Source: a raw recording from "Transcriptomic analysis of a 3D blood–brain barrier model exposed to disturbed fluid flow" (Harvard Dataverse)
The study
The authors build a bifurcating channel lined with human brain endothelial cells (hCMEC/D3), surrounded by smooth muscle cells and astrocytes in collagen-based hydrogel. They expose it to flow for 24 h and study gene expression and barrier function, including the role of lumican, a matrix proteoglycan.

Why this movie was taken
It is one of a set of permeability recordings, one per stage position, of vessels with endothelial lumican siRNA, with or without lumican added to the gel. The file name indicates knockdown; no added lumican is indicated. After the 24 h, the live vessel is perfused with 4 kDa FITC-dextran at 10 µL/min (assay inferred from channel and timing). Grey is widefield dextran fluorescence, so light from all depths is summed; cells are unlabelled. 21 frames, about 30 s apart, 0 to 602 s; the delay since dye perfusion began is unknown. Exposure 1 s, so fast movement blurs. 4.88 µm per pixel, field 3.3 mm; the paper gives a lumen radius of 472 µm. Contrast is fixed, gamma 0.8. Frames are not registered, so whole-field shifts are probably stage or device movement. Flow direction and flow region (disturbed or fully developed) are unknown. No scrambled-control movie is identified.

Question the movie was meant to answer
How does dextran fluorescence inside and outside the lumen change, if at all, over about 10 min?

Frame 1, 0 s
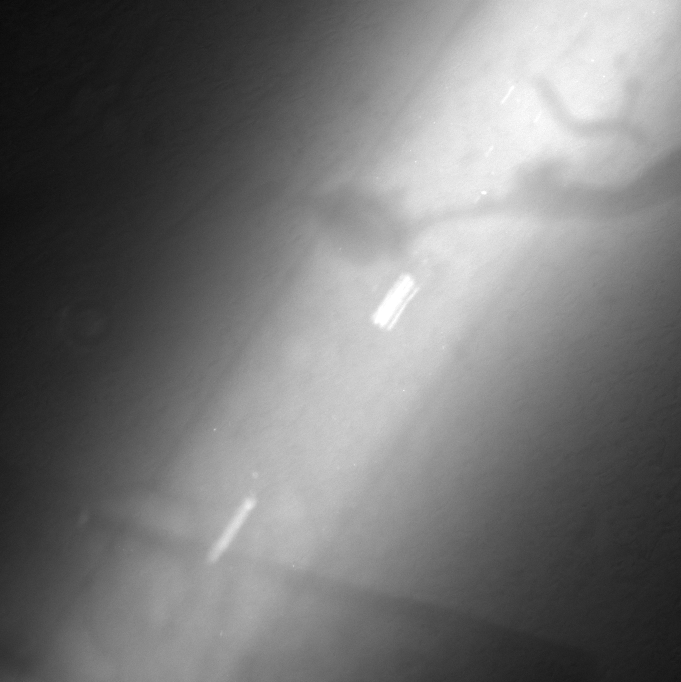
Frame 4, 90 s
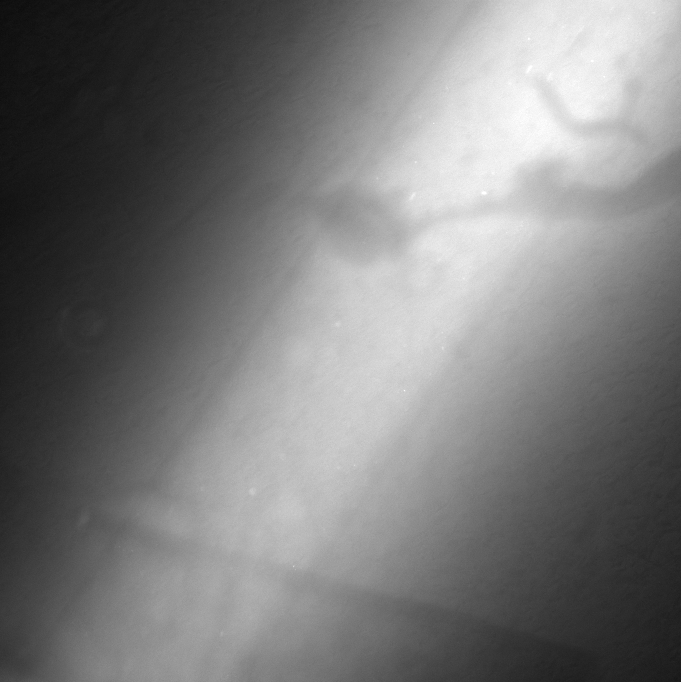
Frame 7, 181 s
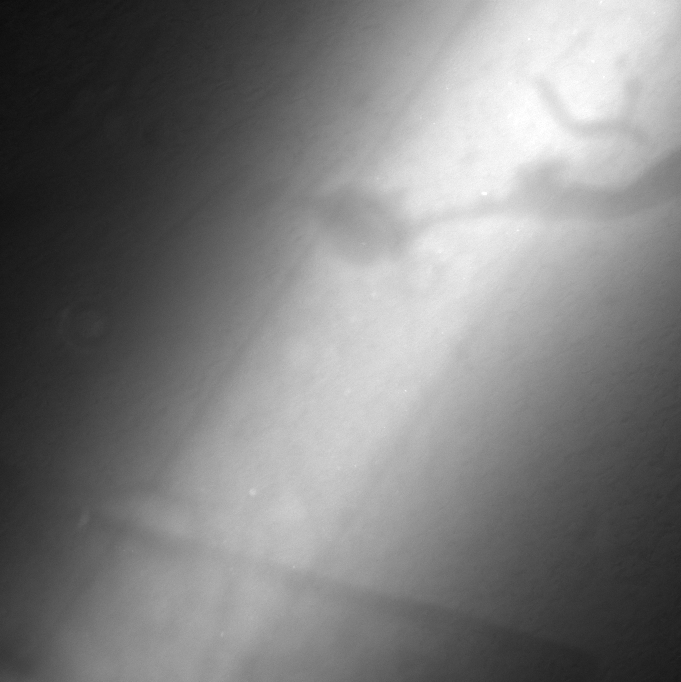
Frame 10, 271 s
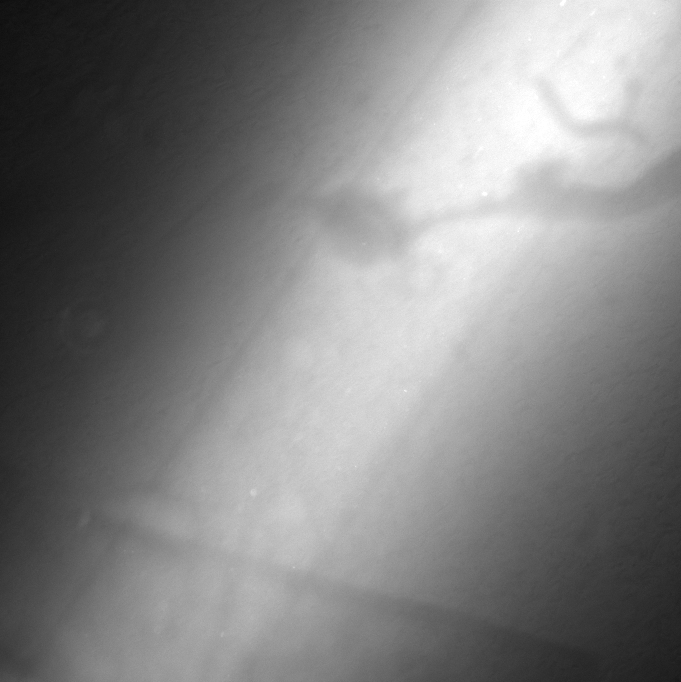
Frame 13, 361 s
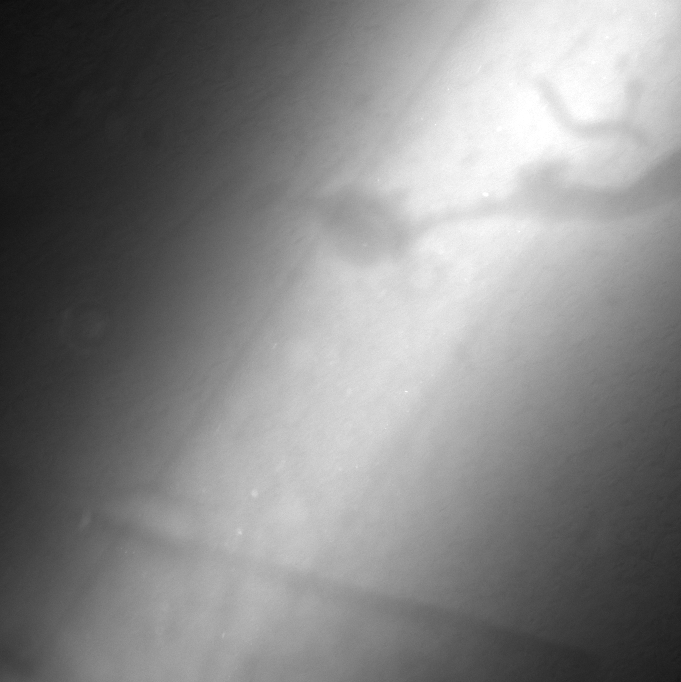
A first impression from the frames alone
Large bright bodies follow nearly one lane through the lumen for ten minutes, and the two round retained bodies lie on it. Seen: by eye on the contact sheets, most of the big streaks at 0, 30, 241, 301, 331 and 391 s fall close to one straight line, within a small fraction of the roughly 0.9 mm lumen width. The 602 s pair is somewhat off it. The round bodies retained from 30 s and from 331 s lie on the same line. The clear exception is a thin, sharp streak nearer the opposite wall at 301 s. Bodies shed at random from the whole endothelium should be spread across the lumen. Inference: either one upstream site releases them into a single streamline, or dense cell clusters settle to the lowest line of the round channel. Settling would also explain why bodies near the projected middle move below the expected peak speed and why some lodge there. The earlier notes treated source and lodging as separate unknowns; a shared lane links them.

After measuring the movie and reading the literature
Drifting debris keeps to one vessel's midline
In one recording of an engineered brain vessel, 14 of 18 large bright bodies and 57 of 60 small specks drift within a narrow strip along the middle of the channel as seen from below, perhaps because material sinks to the floor of a round tube, though depth was never measured.

The deciding test, the depth of the bodies, cannot be run on these files, and several measurements count against simple settling. The lane itself is real in this one movie.

With the walls fitted, 14 of 18 large moving bodies lie within a fifth of the half-width of the midline, and 9 of 12 still do without the busy frame at 301 s. Random placement over the cross-section would rarely give so tight a spread, even counting each frame once, though these tests were chosen after the lane was seen. Four bodies lie outside, including the thin streak at 0.76 and most of the last frame's group. Small specks, not used by the first reader, follow the same lane: 57 of 60 within 0.4, with a mean indistinguishable from the midline. Synthetic streaks were recovered at every offset, and reversed-contrast and outside-lumen counts are low, so detection does not create the lane. Summing over depth would push wall-bound bodies towards the edges in projection, not the middle, but it hides whether the lane lies at one depth.

Why the lane exists is inference. The microscope looks up along gravity, and a level round channel is lowest at its midline. Specks move at a few hundredths of the nominal peak speed, so they are probably near a wall. Two bodies lodge on the lane. For specks, sinking to the floor is the simplest account.

Clumps fit less well. Fifteen of 18 move faster than floor contact allows at 10 uL/min, and ten of 18 faster even at twice that flow. Broader bodies seemed faster in the pooled data, but within large bodies or within specks the relation is not detectable, so I withdraw it. Clumps may instead enter in midstream and be still sinking, or local flow may exceed nominal. Buoyant material at the roof would look the same.

None of five other movies repeats a centred lane. In pos2, eight of eight short streaks lie on one side; in ECM_lum pos1, 11 of 12 detections do; two streaks in a third run near its one visible wall. Tilt, channel shape or source could explain this; none was tested.

Nothing identifies the bodies as endothelial cells or links them to lumican loss, and there is no control movie. The source passages read do not mention moving bodies. The nearest opened paper describes settling in a horizontal round syringe. What is left is one measured example of probably ordinary transport, and a caution about debris within the imaged lumen.

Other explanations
1. Midstream entry or an upstream source feeding the mid-plane streamlines, for the large bodies (about 30%; may coexist with settled specks). For: clump speeds too high for floor contact; bursts (6 of 18 in frame 11); in pos2 one large body crosses between the lines at over 1 mm/s. Against: slow specks share the same centred lane; a source at the wall need not give a centred one. Flow direction and source are unknown.
2. Buoyant material along the roof (about 10%). Identical projection; not testable here.
3. A groove, deposit or other local channel shape that guides material (about 8%). Would suit off-centre lanes elsewhere; untested.
4. Chance or choice of streaks by eye, detection bias, or random release with no later focusing (together about 2%). Rejected by null tests, specks, injection and reversed-contrast counts.
5. Inertial focusing: negligible, Reynolds number about 0.2 (arithmetic).
Projection: the view sums all depths, so "one lane" means lateral position only. Projection of bodies spread round the wall would pile them at the edges, not the middle, so it did not create the lane; but it hides whether they share one depth. The 30 s interval prevents following any body.

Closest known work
PMC12000163 (passages opened): models and measures particles settling in a horizontal round syringe. Same: slow flow in a horizontal circular vessel, gravity takes particles to the bottom. Differs: particles stick on reaching the wall; no endothelium and, in the passages read, no lane.
PMC9700938 (source, opened): same vessels, inverted at seeding for even coverage. Differs: no moving debris in the passages read.
PMC10456911 (not opened; search listing only): gravity sedimentation separating live from dead yeast in flow.
Left as new: only a measured midline lane of unidentified debris in one engineered vessel; not found in six searches.

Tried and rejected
- Size-speed correlation as evidence for rolling: withdrawn, gone within classes.
- Edge sharpness as a depth proxy: confounded with size.
- Convergence to the midline along the vessel: Spearman -0.17, p = 0.12, not shown.
- Speed against |offset|: rho -0.07.
- "Slower than the expected peak": weak, since the off-lane streak (about 264 um/s at 0.76) itself needs a peak of at least 625 um/s; nominal flow is an unsafe reference.
- Correction: the earlier draft said 8 of 18 large bodies were in frame 11; it is 6.

